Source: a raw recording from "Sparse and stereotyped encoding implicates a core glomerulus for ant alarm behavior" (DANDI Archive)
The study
The authors image odour-evoked calcium in the antennal lobe, the brain's first smell centre, of living clonal raider ants (Ooceraea biroi), to ask how alarm pheromones are represented across glomeruli and how alike this is between individuals.

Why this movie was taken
It is one of many recordings with alarm pheromones, general odorants or paraffin oil (negative control). A 91-day-old adult worker expresses GCaMP6s in olfactory sensory neurons (ObirOrco-QF2, 15xQUAS-GCaMP6s; the line also carries ie1-DsRed); a glomerulus brightens as calcium rises in their axons. 48% 4-methyl-3-hexanol is given from 2.3 to 7.3 s. Both antennal lobes are in view, one above the other; right is anterior. Left panel: fluorescence, dim planes brightened. Right panel: rise over the first two volumes, black 0% or less to white +343%; falls are not shown, and movement or depth drift can cause speckle, patches or bright edges. Two-photon maximum projection of 8 of 33 planes (35-140 µm deep, 15 µm apart), so depth is lost. 40 volumes, about 1.2 s apart, 0 to 47.18 s; 0.77 µm per pixel. Sideways movement was cancelled per plane; bleaching was not corrected. Contrast is set per movie.

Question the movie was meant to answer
Does calcium change in either antennal lobe around the odour, and if so where, when and how alike on the two sides?

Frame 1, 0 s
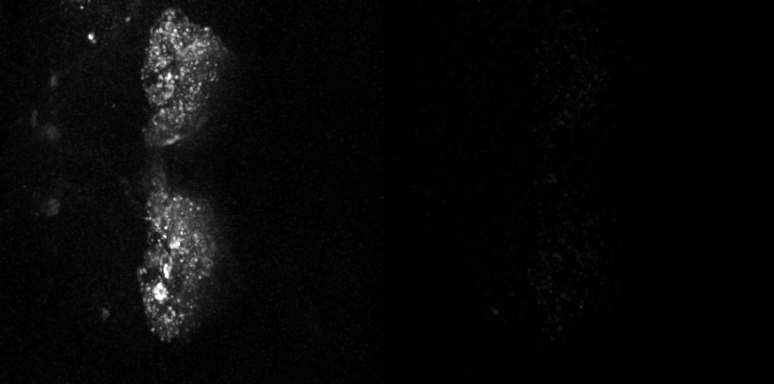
The two antennal lobes of a living worker ant lie on either side of the midline, at rest before the odour arrives. Olfactory sensory neurons in each antenna send their axons into the lobe on the same side. In insects generally, neurons that share a receptor converge on the same glomerulus, where they synapse onto projection neurons and local interneurons. Clonal raider ants have about 500 glomeruli per lobe, so odour identity can be encoded by which few become active. Orco, the co-receptor that odorant receptors need, drives GCaMP6s here, so the signal reports calcium in sensory axons rather than in their targets.

The test odour, 4-methyl-3-hexanol, is closely related to the ant's own alarm pheromone 4-methyl-3-heptanol. Receptors that bind it should depolarise their neurons, and spikes should open calcium channels in the axon terminals.

For now, both lobes glow with a granular resting signal, and one has a few much brighter patches toward its posterior side. These could reflect denser axons, more reporter or higher resting calcium; one frame cannot tell. The change map shows only faint speckle, as expected of a volume that helps define the baseline, so no glomerulus yet shows a response.

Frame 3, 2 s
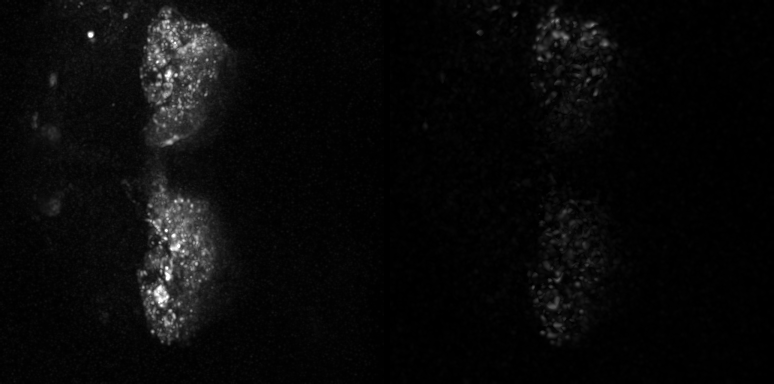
Sensory axons in both lobes show no convincing odour response yet, although this volume falls right around valve opening at 2.3 s. Odour still has to reach the antennae and bind receptors, spikes must then travel to the lobe, and GCaMP6s needs a few hundred milliseconds more to brighten, so little calcium signal is expected this early.

The change map does jump after two quiet volumes, but as fine, elongated grains scattered through both lobes and onto small bright spots outside them, while the resting pattern of axon terminals is nearly the same. Receptor-driven input should instead fill whole glomeruli. The brain probably shifted slightly in depth: a faint body posterior to one lobe fades, and this is also the first volume that does not itself set the baseline. A weak, widespread early calcium rise cannot be excluded; if real, it should grow and settle into discrete glomeruli in the next volumes.

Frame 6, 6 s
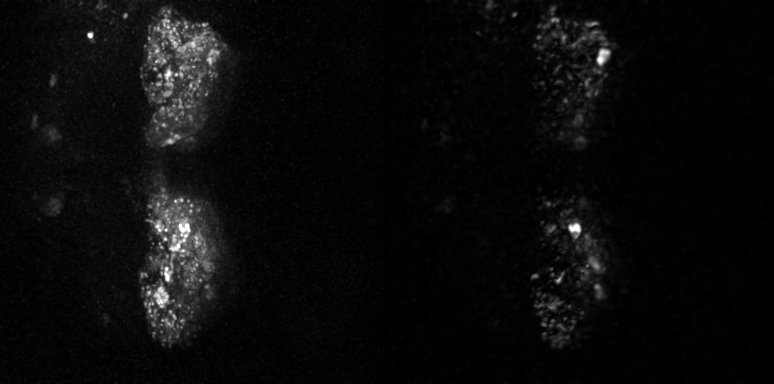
Olfactory sensory axons now respond to the odour in both lobes, in a few compact sites rather than across the whole lobe. Nothing discrete stands out at 4 s; faint patches appear near the anterior margins at 5 s, and by 6 s one site per lobe brightens strongly, each roughly 9-10 µm across, about the size of a glomerulus. The one nearer the midline looks two-lobed, so it may be two neighbours. Probably odour arriving at the antennae accounts for most of the delay after valve opening, and receptor-driven spikes then let calcium into the terminals.

Weaker patches light up anteriorly in both lobes. The strongest sites are not mirror images: one is anterior and lateral, the other more medial. Weaker patches lie near the mirror position of each, so the same glomeruli may be responding with different apparent strength, perhaps because of tilt or sampled depth. The earlier grains never merged into glomeruli, which favours movement.

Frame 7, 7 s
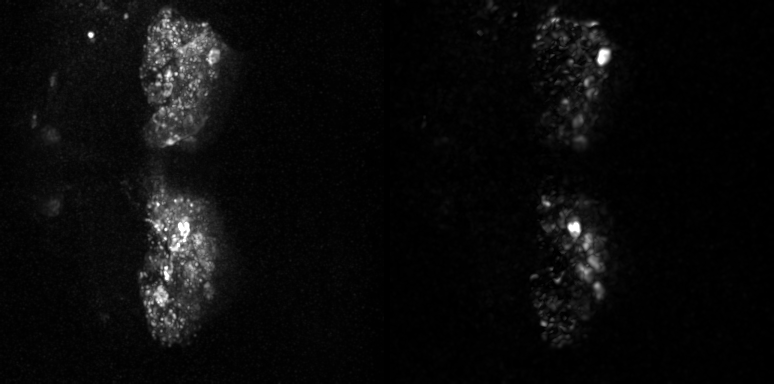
The olfactory sensory axons are recruiting more glomeruli while the odour is still on, so the response is both strengthening and broadening. The two sites that led at 6 s hold their places and brighten to the top of the display range. Around them, weaker sites become clear: in the lobe with the medial leader, several rounded, glomerulus-sized patches now form a chain along the anterior side, and the other lobe gains fainter ones toward its medial end. A smaller spot also lights up at the posterior edge of the medial-leader lobe near the midline, so input is not purely anterior.

Recruitment is only partly staggered. The two chain sites farthest from the medial leader were already about 100-130% above baseline at 6 s, so they probably started with the leaders and only now stand out. The leader's nearest neighbour and a chain patch behind the outer sites more than double between 6 and 7 s, so they join later, perhaps because their receptors need more odour.

Both lobes respond, but the wider spread on one side keeps the match imperfect; a real difference in drive and unequal sampling in depth both remain possible. The hooked streaks farther back fade while the patches grow, as expected of movement edges rather than input.

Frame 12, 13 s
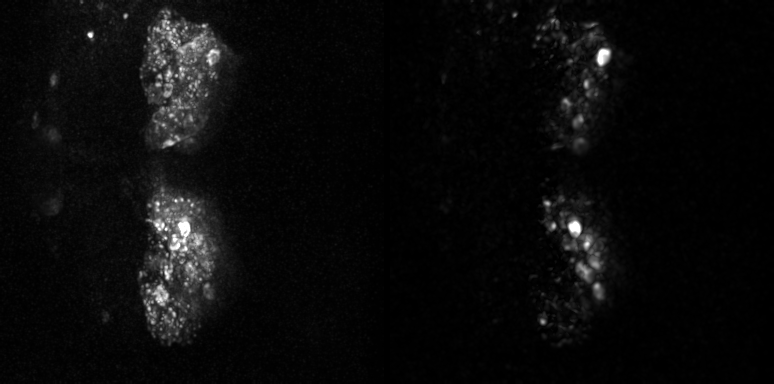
The olfactory sensory axons keep their calcium raised well after the valve closes at 7.3 s, in largely the same glomeruli. The two leading sites stay bright through 13 s. The medial one fills in from two lobes to an oval, though a saturated display could hide a boundary between neighbours, or an early decline. At 8-11 s the movement grains largely clear from the lateral-leader lobe while its patches stay, which makes a real calcium signal the likelier reading. Two small posterior spots in the medial-leader lobe, one near the midline and one lateral, stay raised too.

The anterior chain beside the medial leader sharpens by 8 s and then behaves unevenly. The patch behind the outer sites, one of the strongest, loses about a third by 13 s, the leader's neighbour eases slightly, and the two outer sites change little. Early recovery is therefore not set by response strength alone. Depth drift may contribute: medial sites in the other lobe dip at 10-11 s and return at 12-13 s, as movement-like grains also reappear.

If odour leaves with the same lag of a few seconds with which it arrived, part of this persistence is simply late delivery. Lingering odour, continued receptor firing or slow calcium clearance probably adds to it, with GCaMP6s decay stretching the tail. Both lobes share this sustained course, but the medial-leader side still recruits more strongly.

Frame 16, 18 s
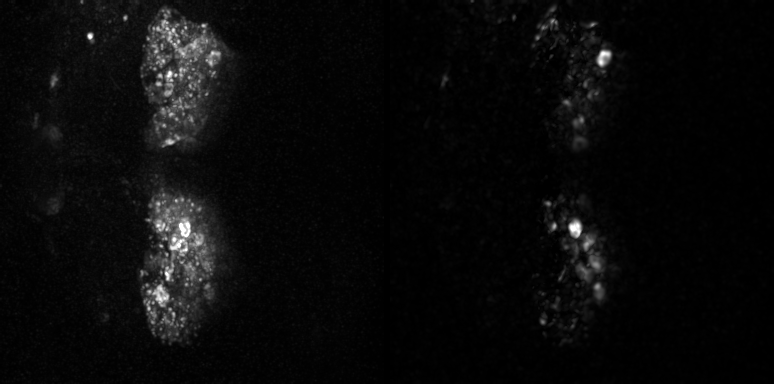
The olfactory sensory axons are slowly recovering in both lobes, with no new glomerulus clearly joining. Recovery is uneven. In the anterior chain beside the medial leader, the patch behind the outer sites has lost more than half of its rise by 18 s, while the two outer sites keep about 70%, close to the share kept by the lateral leader. The medial patches in the other lobe fade unevenly from 13 s.

The two leading sites still dominate, but their solid bright cores break up by 17-18 s, so calcium is falling in the lateral one and probably in the medial one. The medial one again shows bright lobed rims around darker centres in the fluorescence, which supports the earlier suspicion that saturation had hidden internal structure. In bees, sensory axon branches stay mainly in the outer region of a glomerulus [PMC4148592], so the rims may be terminals around sensory-poor cores, belonging to one glomerulus or two neighbours.

Eleven seconds after valve closure, GCaMP6s decay alone is unlikely to explain this tail; lingering odour or continued firing probably contributes. Bleaching and depth drift could exaggerate the decline, and a body outside the lobes brightens as movement-like streaks persist.

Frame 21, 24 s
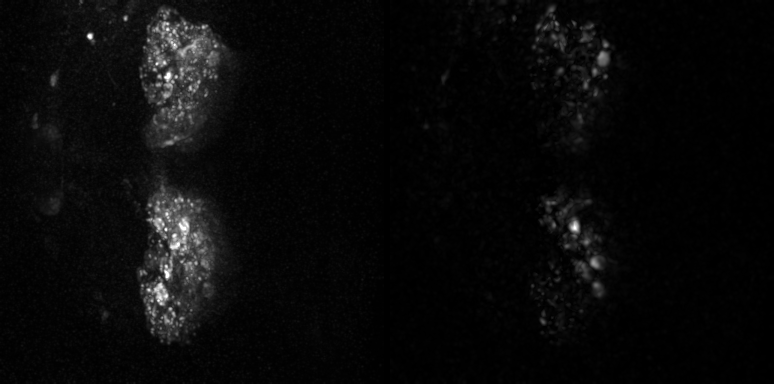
The olfactory sensory axons continue to recover in both lobes, and the two leading sites now lose calcium clearly. The anterior-lateral one dims steadily from near-saturated at 18-19 s to mid-range by 24 s, while the medial one shrinks to a smaller bright core but remains the strongest. Medial patches in the lateral-leader lobe have almost merged with background.

Recovery still does not follow response strength. In the anterior chain, the site nearest the medial leader fades, yet two farther along remain compact. The outermost dims slowly, while the one next to it swings between about 125% and 155% above baseline with no net fall. Receptors may release this alcohol at different rates, or local inhibition of the terminals may differ.

A new odour-driven rise is unlikely at that site: its signal goes up and down in successive volumes, 1.2 s apart, without a trend. Slight alternation in sampled depth explains this better than receptor input and may be holding its apparent level up. Seventeen seconds after valve closure, the surviving signal probably still needs lingering odour or slow calcium clearance.

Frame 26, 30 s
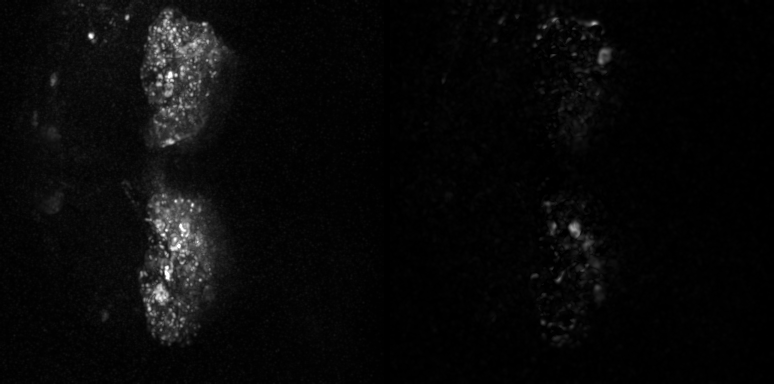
The olfactory sensory axons are moving closer to rest, and each lobe is left with essentially one dominant active site. The medial leader loses its near-saturated core and dims to an intermediate level by 29-30 s, while the anterior-lateral leader also weakens but stays distinct. Both hold their positions and remain above their surroundings about 23 s after valve closure.

The anterior-chain site that had held its level dips at 25 s, returns at 27 s, then drops abruptly to a faint patch by 29-30 s, whereas the outermost site keeps declining smoothly. So sudden a drop suggests that a depth shift had been holding the first site up. By 30 s the lateral leader and most chain sites have each fallen to roughly a quarter to a third of their peak. Weaker sites therefore reach background first mainly because they started lower, not because their terminals recover faster. The medial leader may be slower, but its peak ran off the display scale, so this cannot be judged.

The leaders' long tail probably reflects a shared process, lingering odour or slow calcium clearance, acting on a larger starting response. Streaks along the lateral-leader lobe's edge at 30 s look like movement, not new input.

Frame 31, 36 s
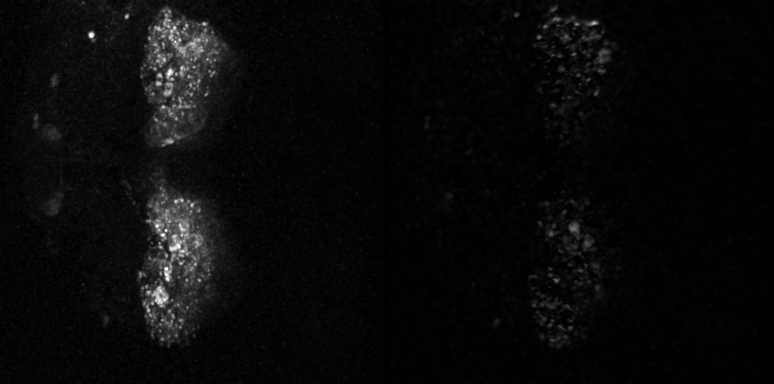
The olfactory sensory axons are well into recovery in both lobes, about 29 s after the valve closed, but the leaders are not yet at rest. The two leading glomerular sites keep losing calcium on a similar course. Both remain compact through 33 s, then dim, and by 36 s they are about 75% (lateral) and 110% (medial) above baseline, only modestly brighter than the surrounding grains. This similar course suggests a shared process, probably odour leaving the antennae while the terminals clear calcium; bleaching would also lower both, but only slightly beside a fall this large.

The neighbour just anterior to the medial leader changes less, so the gap between them narrows. The neighbour may have a slower tail of its own, or depth drift may be holding its signal up.

Patches around the medial leader and in the other lobe brighten at 34 s but fade by 35 s, and streaky grains spread through both lobes at 36 s. Such brief, widespread changes favour movement over renewed receptor input.

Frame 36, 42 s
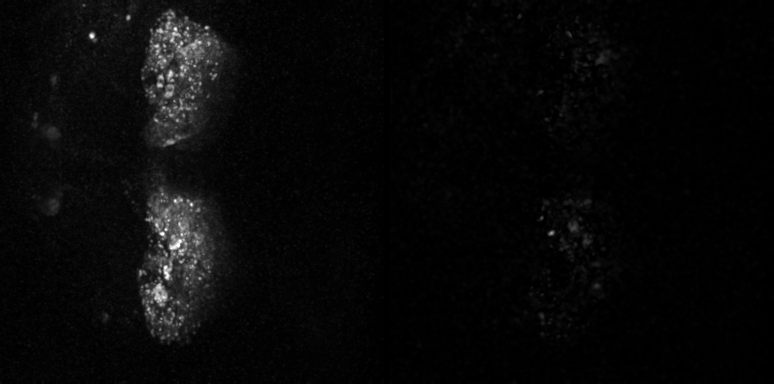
The olfactory sensory axons are now close to rest in both lobes, with only a weak residue in glomeruli that responded earlier. Both leading sites drift slowly downward. At 42 s, about 35 s after valve closure, the streaky grains suddenly clear, probably because the brain has returned near its baseline depth. What survives is the more trustworthy: faint, compact patches at both leaders, at the medial leader's anterior neighbour and at one site farther along that chain. Their match to earlier responders suggests slightly raised calcium, from traces of odour or slow clearance, rather than noise.

The anterior-lateral leader alternates between a ring around a dark centre at 39 and 41 s and a filled patch at 40 and 42 s. Depth shifts probably sample its terminals differently, consistent with axons concentrated in an outer shell. The neighbour's apparent slow tail at 36 s now looks doubtful, since it too is faint. A tiny bright spot posterior to the medial leader at 41-42 s is too small for a glomerulus, so movement is likelier than new input.

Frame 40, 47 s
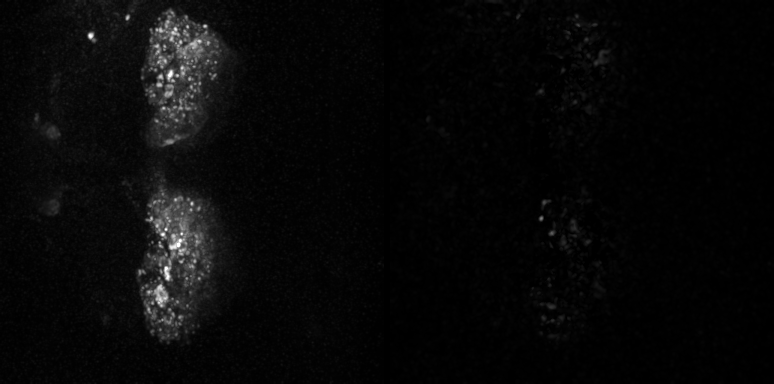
The olfactory sensory axons stay close to rest in both lobes, with no new glomerulus responding. By 47 s, about 40 s after valve closure, both leading sites are faint patches, about 35-40% above baseline and no longer clearly falling, and the chain site farther along has nearly vanished. A trace of raised calcium probably remains in the leaders. Depth stays fairly steady: grains rise only slightly at 44 s and then stay low, although thin fibres beside the medial end of one lobe drift in and out of view.

The tiny posterior spot has lasted and gained neighbours along that lobe's edge. A slow tissue shift is still likelier than calcium in individual axons, since small bright posterior spots also persist late in this ant's paraffin-oil trial.

Overall, a few glomeruli in each lobe responded by 6 s, outlasted the odour and recovered over tens of seconds. The time course was similar on both sides, but the spatial match was only partial. In the same ant's paraffin-oil trial the leading sites did not brighten, so the odour rather than valve switching very probably drove the response.

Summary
Each antenna's olfactory sensory neurons send axons to glomeruli in the antennal lobe on the same side; odour binding to Orco-containing receptors should drive spikes that let calcium into the axon terminals. Both lobes were at rest at 0 s, and the scattered grains around valve opening were probably movement, since they also appear in this ant's paraffin-oil trial. Faint anterior patches appeared at 5 s, and by 6 s one glomerulus-sized site per lobe led the response, a delay probably set mostly by odour delivery. By 7 s more glomeruli had joined, notably an anterior chain beside the medial leader, with small posterior spots in the same lobe.

The terminals kept calcium raised after the valve closed at 7.3 s, with both leaders strong at 18 s. Recovery was uneven but not ordered by response strength: by 30 s the lateral leader and most chain sites had fallen to about a quarter to a third of their peak. The leaders were about 75% and 110% above baseline at 36 s and 35-40% at 47 s. Lingering odour, continued receptor firing and slow calcium clearance probably all lengthened this recovery. Depth shifts make its exact shape uncertain; bleaching contributes little.

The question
The movie answers most of this. It clearly shows calcium rising in both lobes after odour onset, in about a dozen discrete sites led by one per lobe, mostly anterior (6-7 s), lasting beyond the odour (18 s) and faint by 42-47 s. The time course is similar on the two sides.

Spatial likeness remains unresolved. The leader is anterior-lateral in one lobe and medial in the other, and the medial-leader lobe recruits more strongly. A second trial of the same odour in this ant repeats both leaders and this imbalance, so it is not trial-to-trial noise. Tilt, unequal depth sampling and the projection could still create it, so glomeruli cannot be matched securely. In the same ant's paraffin-oil trial neither leader brightened, and this laboratory's olfactometer is described as redirecting an existing air stream through the vial [PMC11265976], so the odour rather than an air pulse very probably caused the rise.

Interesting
1. Each leading site has a weaker counterpart near its mirror position in the other lobe (7 and 18 s), within about one glomerulus diameter. The same glomeruli may respond on both sides with different apparent strength. In the right lobes of two other ants given this odour, the strongest site is also anterior-lateral. Confidence is low to moderate. Matching glomeruli in the full volume and stimulating each antenna separately would test this.

2. The leaders outlast valve closure by over 20 s, longer than GCaMP6s decay alone should explain, and do so again in the repeat trial. The lateral leader declines by about the same fraction as most weaker chain sites, which favours a shared cause such as lingering odour over a special property of the strongest receptors, although sustained firing could still prolong an alarm-like signal. The persistence is well supported; its cause is not. Measuring odour at the antenna with a photoionisation detector, recording from the antenna and varying dose would separate these.

3. The medial leader shows bright lobed rims around darker centres (18 s). Sensory terminals may occupy an outer shell, as in bees [PMC4148592], or two glomeruli may adjoin. Confidence is moderate for the rims and low for either interpretation. Finer depth sampling, then synaptic staining of the same lobe, would decide.

